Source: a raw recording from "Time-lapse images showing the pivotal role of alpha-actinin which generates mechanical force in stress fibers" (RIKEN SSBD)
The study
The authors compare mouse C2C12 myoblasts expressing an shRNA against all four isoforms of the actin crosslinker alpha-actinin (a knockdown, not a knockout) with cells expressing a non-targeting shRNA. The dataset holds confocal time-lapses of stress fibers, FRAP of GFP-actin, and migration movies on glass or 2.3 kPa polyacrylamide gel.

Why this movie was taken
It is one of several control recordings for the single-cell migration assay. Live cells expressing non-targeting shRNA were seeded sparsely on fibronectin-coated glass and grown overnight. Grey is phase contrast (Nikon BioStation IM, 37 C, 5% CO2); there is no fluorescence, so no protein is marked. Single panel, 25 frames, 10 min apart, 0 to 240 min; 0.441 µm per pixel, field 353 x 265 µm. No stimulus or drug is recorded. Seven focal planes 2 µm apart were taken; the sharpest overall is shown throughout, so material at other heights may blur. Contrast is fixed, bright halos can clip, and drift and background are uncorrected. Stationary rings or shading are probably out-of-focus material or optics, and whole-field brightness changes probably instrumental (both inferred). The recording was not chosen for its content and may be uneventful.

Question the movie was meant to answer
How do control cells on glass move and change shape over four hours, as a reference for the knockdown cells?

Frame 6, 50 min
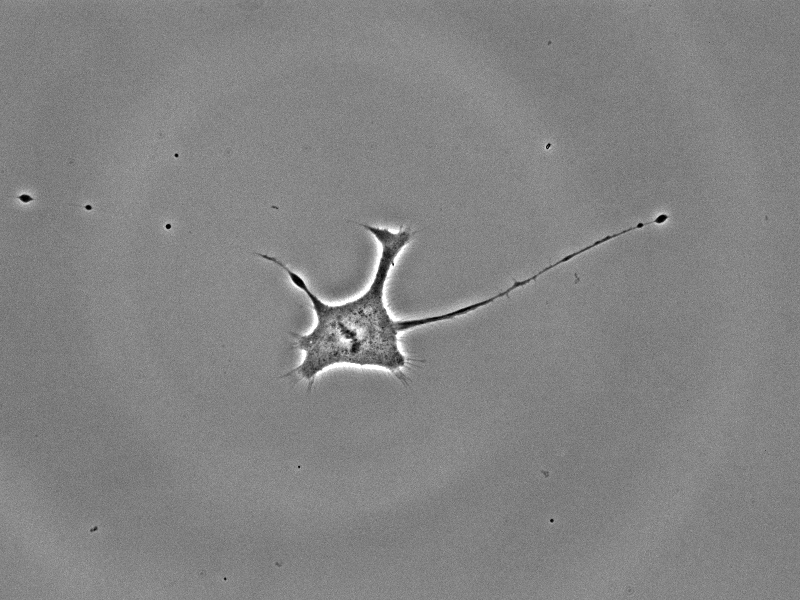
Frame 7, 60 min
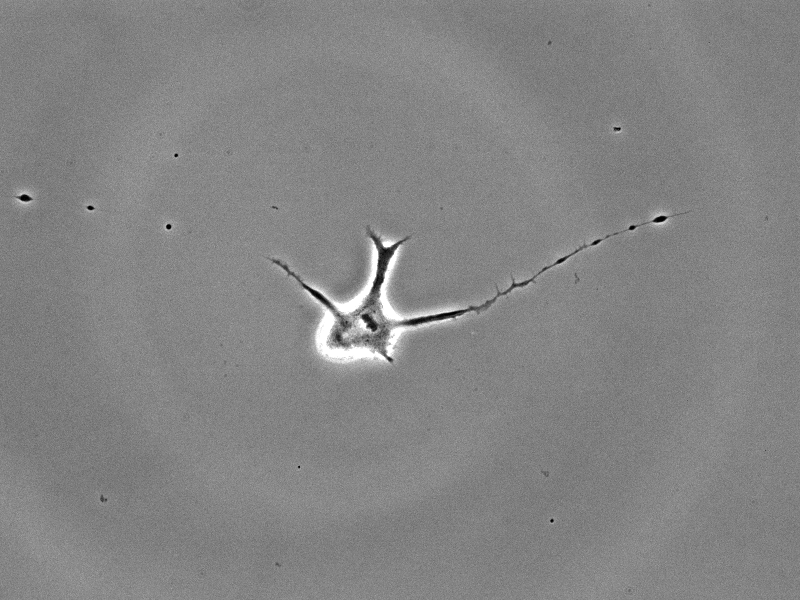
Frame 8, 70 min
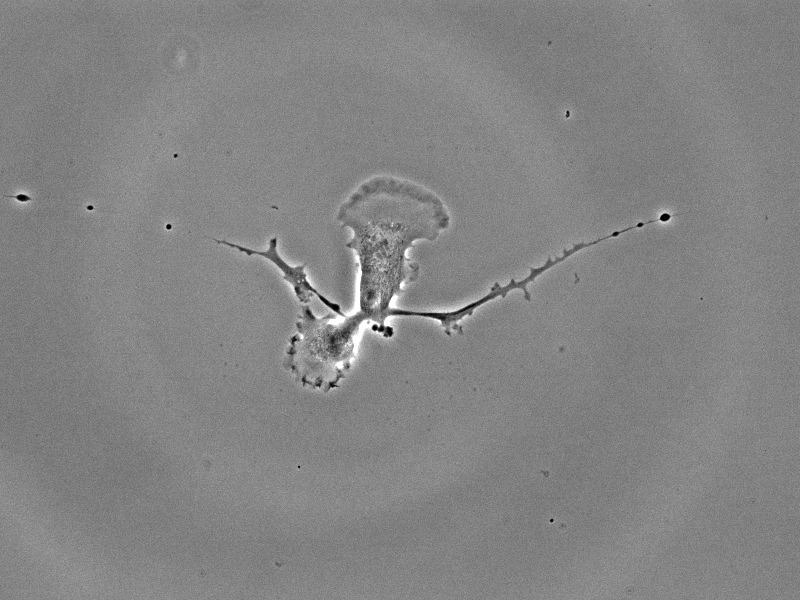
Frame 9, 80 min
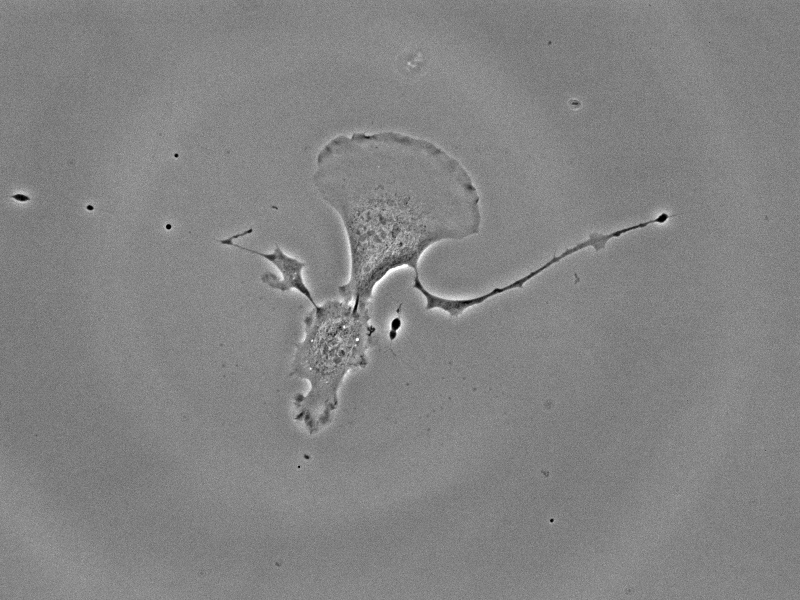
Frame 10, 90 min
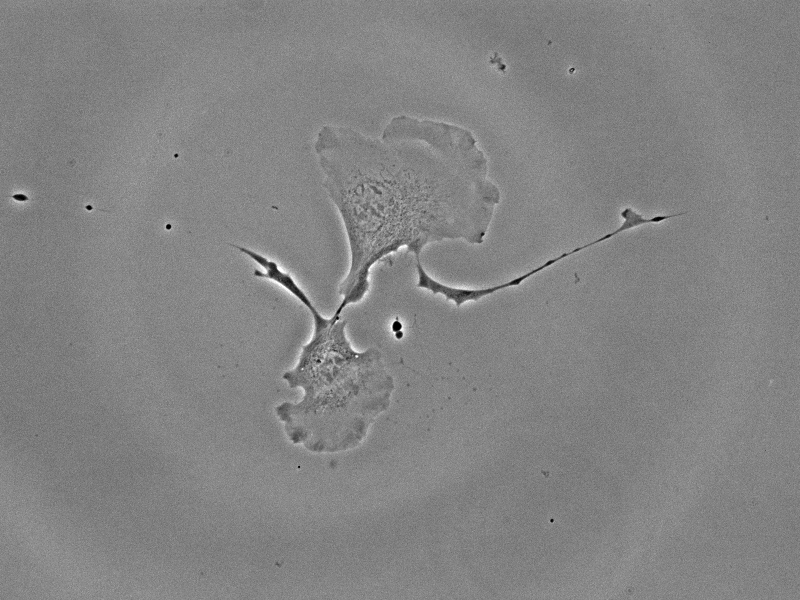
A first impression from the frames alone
Anchored processes protrude far from the cell bodies around mitotic exit, and the activity in the long tail seems to move outward. Seen: the tail is a nearly smooth beaded thread before division. A few side spikes appear by 50-60 min, many more by 70 min on both the tail and the opposite strand. At 80 min the strand carries its own small ruffled sheet, separated from the lower daughter's body by a thin neck. At 90 min a small lobe appears near the tail's distal end. By 100 min both lobe and sheet have gone. Known: falling Cdk1 activity allows adhesion and branched actin to rebuild, and outward-moving actin waves occur in neurites. Inference: the exit signal, or a bolus of cytoplasm and actin, may reach remote thin processes within about 10 min and travel outward along the tail. Alternatively, pressure from cleavage refills the tubes and the spikes are passive. Spikes already present in metaphase suggest that protrusion restarts there before the body, or that retraction simply exposed side fibres.

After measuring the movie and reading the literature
Ruffle seems to travel out along dividing cell's tail
In one dividing muscle precursor cell, side spikes and then a small ruffle appeared at successively more distant places on its thin 140-µm tail; a non-dividing cell in a sister movie made similar outward-moving ruffles five times, so division is not needed for them and at most may have set the timing of this one.

What could not be tested comes first: nothing is labelled, frames are 10 min apart, and only two divisions were seen, one with a long tail. The one available test of whether division is needed came out against it.

A control myoblast divides without fully rounding, keeping a thin tail about 140 µm long and a shorter opposite strand. The reader saw both sprout around mitotic exit, with activity in the tail moving outward. That is in the pixels. In all five frames from 0 to 40 min the tail carries no flat lateral membrane. A few spikes appear at 50–60 min, around metaphase; at 70 min, with the cell furrowed, 23 µm of tail length is flat and spiky. At 80 min this is mostly one lobe and at 90 min a ruffled lobe nearer the tip. Its median position goes 40, 77, 97 µm, or 3.7 then 2.0 µm/min; a second measure gives 3.1 then 1.3, and no movement between 60 and 70 min. The field does not drift. The opposite strand bears its own sheet at 80 min, collapsed by 90, though part of that strand looks like an older remnant.

The cause is another matter. In a sister movie, one process of a cell that never divides sends ruffled lobes outward five times in four hours, mostly at 2.1–2.6 µm/min, its tip shortening as a lobe nears. Two further episodes there lingered or went back. These features match actin waves in neurites, though they are less frequent. The only other division lacks an isolated lobe: the daughter's lamella engulfed its short process. A beaded tail in another control stays quiet.

The simplest account is an ordinary protrusive wave in a process that outlasted mitosis, as processes of elongated endothelial cells do. Mitotic exit may have released it, because protrusion resumed across the cell at 70 min, but one event cannot show that.

Refilling by cytoplasm may contribute: tail area rose 60% at 70 min and the distal tail darkened later. Yet both measures had similar values at 0 min, and refilling does not explain ruffled sheets or the non-dividing cell. Exposed old fibres might explain the first spikes only. A Cdk1 signal travelling along the tail is untested and unnecessary. Three separate protrusions in distal order remain possible at this sampling.

The likely source paper could not be opened; the record and the review passages read do not mention this. What is left as new is one coincidence of a known kind of wave with mitotic exit.

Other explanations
1. Cytoplasm pushed out by rounding or cleavage refills the tube and spikes are passive. For: tail area rises 60% at 70 min and the distal part darkens later. Against: thin flat sheets, spikes and a ruffled lobe, not dense round beads; area only returns to its 0-min value; a non-dividing cell does the same. May contribute; about 15% as main cause. 
2. Old side fibres exposed by thinning. For: proximal shaft thick at 0–40 min, some spikes precede anaphase. Against: smooth thin thread at the spike sites at 30 min; sheets at 80–90 min on formerly thin shaft. Possible for the few 50–60 min spikes; under 5% for the whole. 
3. Separate local protrusions that happen to appear in distal order, made to look like motion by 10-min sampling. Three positions are weak evidence, and two NT_14 episodes did not go outward. About 13%. 
4. A Cdk1-loss signal travelling along the tail. Untested; spikes at metaphase and waves without division do not need it. Under 5%; a global permissive loss of Cdk1 activity remains plausible. 
5. Focus, drift or debris: fixed speck, zero measured shift, sharp attached lobes. Under 2%.

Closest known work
Nearest: PMC5741660 (opened, passages): growth-cone-like actin waves in hippocampal neurites, mainly anterograde, mean 2.2 ± 0.4 µm/min, 2–3 per hour, tip retracts as the wave nears. Same: form, direction, speed, and tip behaviour in NT_14. Differs: labelled actin, neurons; here unlabelled myoblasts, about 1.25 per hour in NT_14, and one dividing cell. 
PMC7619237 (opened, passages): elongated endothelial cells keep processes and active filopodia through 'isomorphic' mitosis. Same: process kept, spikes before anaphase. Differs: no wave at exit in the passages returned. 
PMC7614879 (not opened; search abstract): retraction fibres as memory of interphase shape, and respreading. 
PMC4805541 (not opened; abstract): actin waves transiently widen the neurite shaft. 
PMC6168249 (not opened; abstract): actin blobs move both ways at about 1 µm/min in dendrites. 
Left as new: only that one such outward sequence coincided with mitotic exit in a C2C12 tail kept through division.

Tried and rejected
Absolute-contrast kymographs were dominated by the phase halo and did not resolve NT_14's visible waves, so those numbers were discarded; NT_14 positions are by-eye readings from straightened strips. NT_7 was judged by eye only. In a check the straightened path cut a corner near the tip and, at 60 min, at the root; extents there are ignored. That outward lobes are specific to mitotic exit was rejected on NT_14. 
Could the data handling have made it? There is no projection or averaging: one plane of seven is shown at each time, the sharpest overall, so apparent thickness and darkness may change with plane and darkness is only a rough proxy. Plane choice cannot plausibly move an attached lobe by 20–37 µm. Ten-minute sampling is the real risk: it can make separate protrusions look like travel. 
No paper on waves along processes at mitotic exit was found in the searches made; one last search was refused, so absence from print is weakly tested.

